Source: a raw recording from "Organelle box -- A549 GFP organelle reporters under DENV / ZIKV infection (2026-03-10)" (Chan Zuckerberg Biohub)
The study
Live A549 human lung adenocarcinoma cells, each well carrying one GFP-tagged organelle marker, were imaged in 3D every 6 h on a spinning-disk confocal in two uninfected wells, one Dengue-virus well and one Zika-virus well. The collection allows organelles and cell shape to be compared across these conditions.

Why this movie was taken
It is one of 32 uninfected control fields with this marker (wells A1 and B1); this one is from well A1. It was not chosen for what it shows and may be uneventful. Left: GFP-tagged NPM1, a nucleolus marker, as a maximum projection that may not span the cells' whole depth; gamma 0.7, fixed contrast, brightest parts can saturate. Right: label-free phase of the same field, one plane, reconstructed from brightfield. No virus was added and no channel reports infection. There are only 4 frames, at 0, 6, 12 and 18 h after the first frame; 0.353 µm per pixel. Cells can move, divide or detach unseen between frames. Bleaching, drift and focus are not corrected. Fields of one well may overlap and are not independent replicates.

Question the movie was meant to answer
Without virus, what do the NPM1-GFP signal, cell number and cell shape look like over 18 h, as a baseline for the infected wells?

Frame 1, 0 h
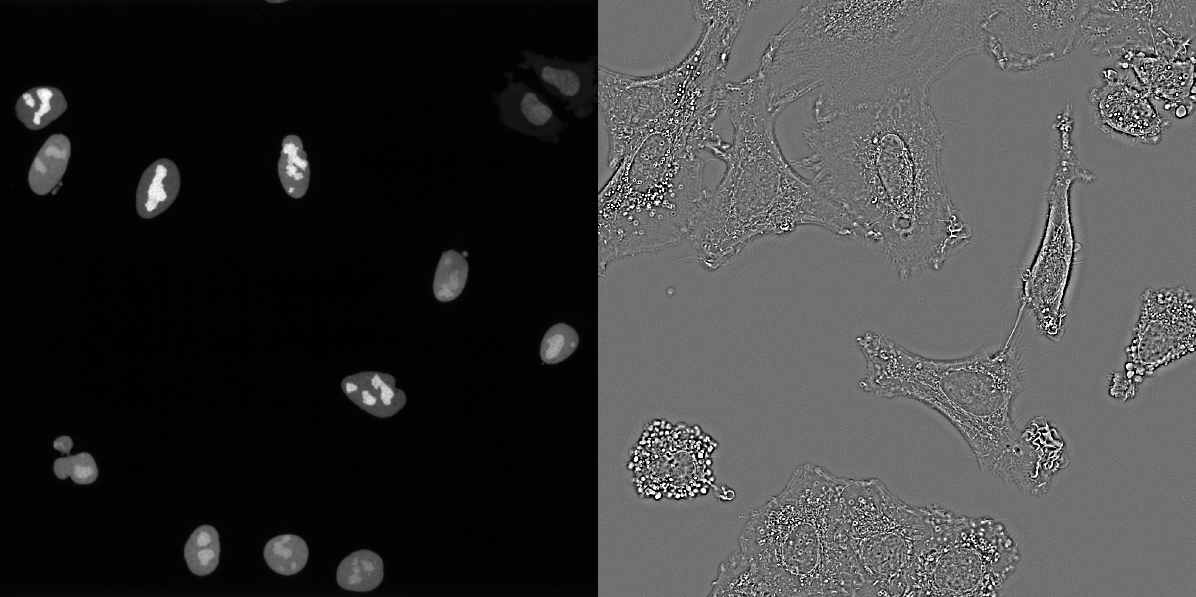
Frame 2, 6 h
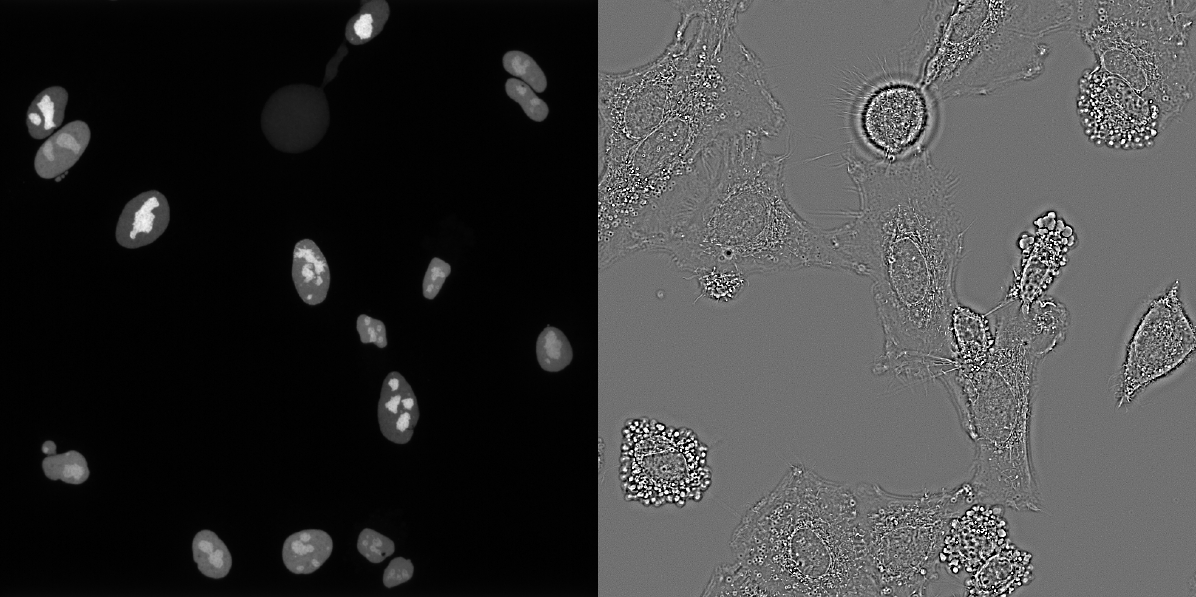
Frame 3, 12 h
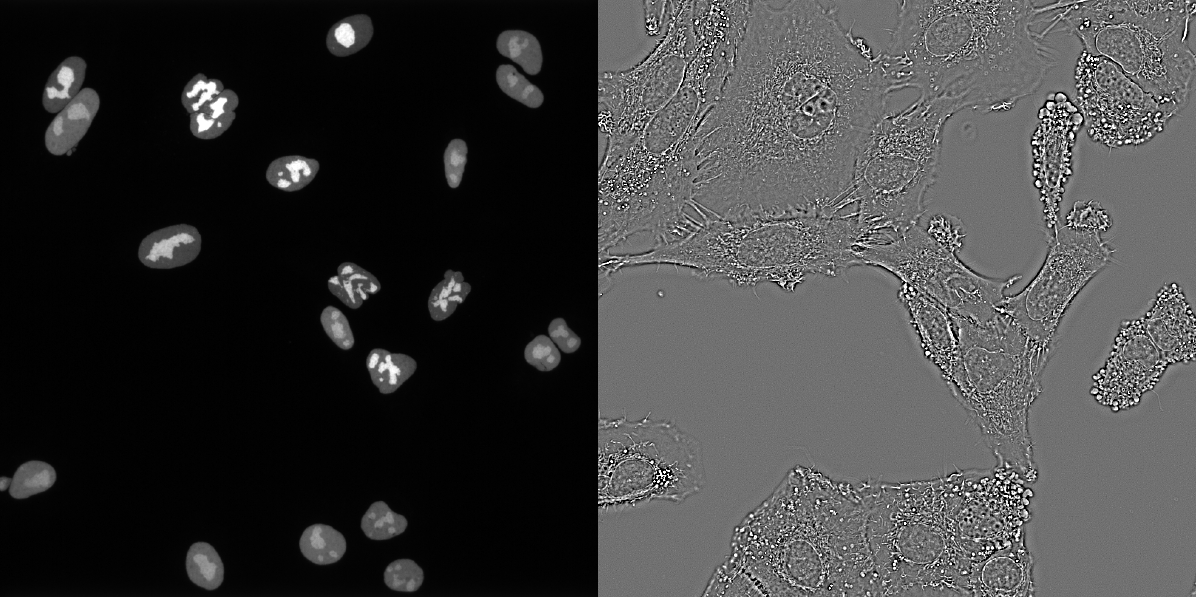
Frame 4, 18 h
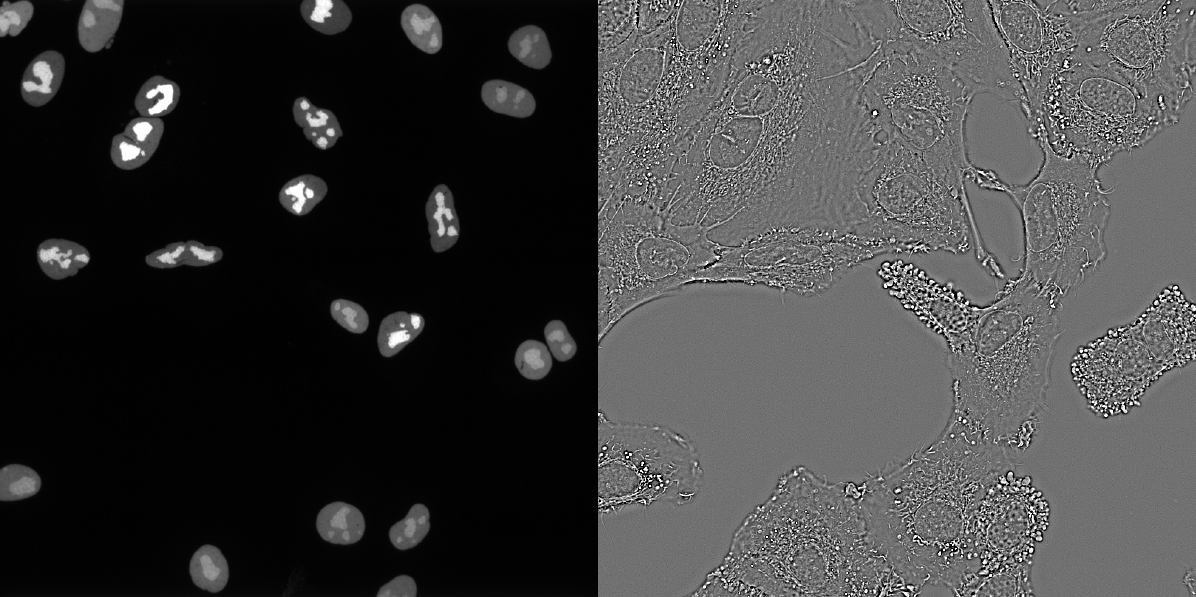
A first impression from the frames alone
Two persistent NPM1 partition states that inferred daughters share with their parent. One group has intense nucleoli over a dim nucleoplasm; the other has weak nucleoli over a usually brighter nucleoplasm. Followed nuclei and inferred daughter pairs keep their type, even through probable divisions. A simple expression difference would change total signal, whereas here the nucleolus-to-nucleoplasm ratio differs. This suggests heritable differences in tag stoichiometry, in competition from untagged NPM1, in rRNA output or in NPM1 binding. Lineage is partly assigned from the pattern, so the inheritance claim is partly circular.

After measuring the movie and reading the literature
NPM1 reporter cells come in two stable kinds
Cells carrying the same glowing nucleolus marker fall into two kinds, one gathering it strongly in the nucleolus and one only weakly; in four virus-free fields, tracked nuclei kept their kind in 96 of 98 six-hour steps, and the cause, perhaps a culture mixing two genetic versions of the marker, was not tested.

First, what could not be tested: no image here shows genotype, untagged NPM1 or a second nucleolar protein, so the cause is inferred. What is seen is two classes and their persistence.

NPM1 is a protein of the granular outer nucleolus, held by pentamer formation and by binding RNA and arginine-rich partners (PMC4786410). In this A549 reporter line some nuclei have blazing nucleoli over a dim nucleoplasm; others have nucleoli only slightly brighter than a brighter nucleoplasm.

After undoing the display gamma, the nucleolus-to-nucleoplasm ratio forms two modes, medians about 1.8 and 4.7, with 10 of 373 readings between 2.1 and 3.0. Both classes occur in all six movies, including both uninfected wells. The compartments differ in opposite directions, so focus, exposure or expression alone does not explain it, and a maximum projection would not brighten one nucleoplasm beside another. Total signal is alike in well B1 but not A1.

Linking nuclei by position only, 96 of 98 classifiable uninfected 6-h links kept their class. One exception is a tracking error revealed by phase; one edge nucleus stays unresolved. With edge and small nuclei removed, a filter set after seeing exceptions, it is 71 of 71, against 53 expected by shuffling. Two ZIKV nuclei, one prophase-like and one abnormal, did change.

Inheritance is weaker evidence. Likely sister pairs agree in 24 of 25 readings against 15 expected, but these are about 20 sites, fresh daughters read low whatever their type, and one pair may be a lobed nucleus. Four weak sites are followed by weak pairs; for one, phase shows the division.

I infer a mixed reporter line, about 60%. Tag editing leaves cells with mutated tags, indels and untouched alleles (PMC11037917), and NPM1 altered at its C terminus is retained poorly, to a degree set by wild-type NPM1 (PMC5383266, a check, the nearest paper). Against it: those mutants are largely cytoplasmic, the strong class is graded, and the line's making is unrecorded. Differing untagged NPM1 dose, or a heritable nucleolar state, remain open. Stress is less likely because weak sites divide and ratios do not drift.

Weak cells look more granular in three of four uninfected fields, not clearly elsewhere.

For users of the archive: the weak fraction runs from 4 to 62% between uninfected fields, so averaged NPM1 intensity or ratio partly reports the mix. Classify cells before comparing wells. I found no printed report of this two-class line.

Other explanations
1) Same tagged protein, different dose of untagged NPM1 (heterozygous, homozygous or null second allele): ~17%. For: hetero-oligomers change localisation. Against: expected graded with brightness; weak ratio is nearly constant. Untested. 2) Non-genetic heritable nucleolar state with identical tag: ~12%. For: granular morphology correlates in uninfected fields. Against: no resolved interphase switch in uninfected fields. Untested. 3) Nucleolar/oxidative stress (PMC5133708): ~7%. For: granular, blebby weak cells in main. Against: four weak sites apparently divide; weak median ratio stable over frames (1.75, 1.66, 1.81, 1.78); other weak cells are flat. 4) Cell-cycle stage: ~2% for the two classes; it does explain intermediates and low readings just after division. 5) Imaging artefact: ~2%. A maximum projection that misses nucleoli in thick cells could lower a ratio, and no z-stack is available, but it would not brighten nucleoplasm by 38% (A1) or 76% (B1) beside unaffected neighbours, and flat weak cells exist. Gamma was undone; clipping only narrows the gap; 6 h sampling affects lineage, not the classes.

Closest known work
Nearest: PMC5383266 (passages opened): GFP/RFP-NPM1 C-terminal mutants in live cells; localisation depends on mutation and endogenous wild-type NPM1. Same: reduced nucleolar retention of tagged NPM1. Differs: transfected designed mutants, largely cytoplasmic. Left as new: two spontaneous classes in one reporter line that persist over 18 h.
PMC4786410 (passages opened): mCherry-NPM1 ΔN is diffuse in the nucleus; designed truncations in Npm1-null MEFs.
PMC11037917 (passages opened): edited split-mNeonGreen clones have diverse genotypes incl. mutated tags and indels; not NPM1, brightness not partition.
PMC11098740 (passages opened): pooled GFP-tag cells incl. NPM1 relocalising with drugs; no two heritable NPM1 classes in passages read.
PMC5133708 (passages opened): stress moves GFP-NPM1 to nucleoplasm; acute.
PMC8304368 (abstract only): AML NPM1 mutants losing one tryptophan partly keep nucleolar protein.

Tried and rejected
Expression difference alone: rejected, compartments change in opposite directions. Single continuous distribution: rejected on pooled and uninfected data. Switch in main: overturned by phase. DENV frame 2: dim; its apparent switches in a check are segmentation failures; excluded from intensity and persistence tests. Virus effect on weak fraction: not claimed. Granularity as a general mark of weak cells: not supported outside uninfected fields. Nucleolar circularity (0.70 weak vs 0.57 strong): threshold-dependent, not used; it could mildly favour a real nucleolar difference.

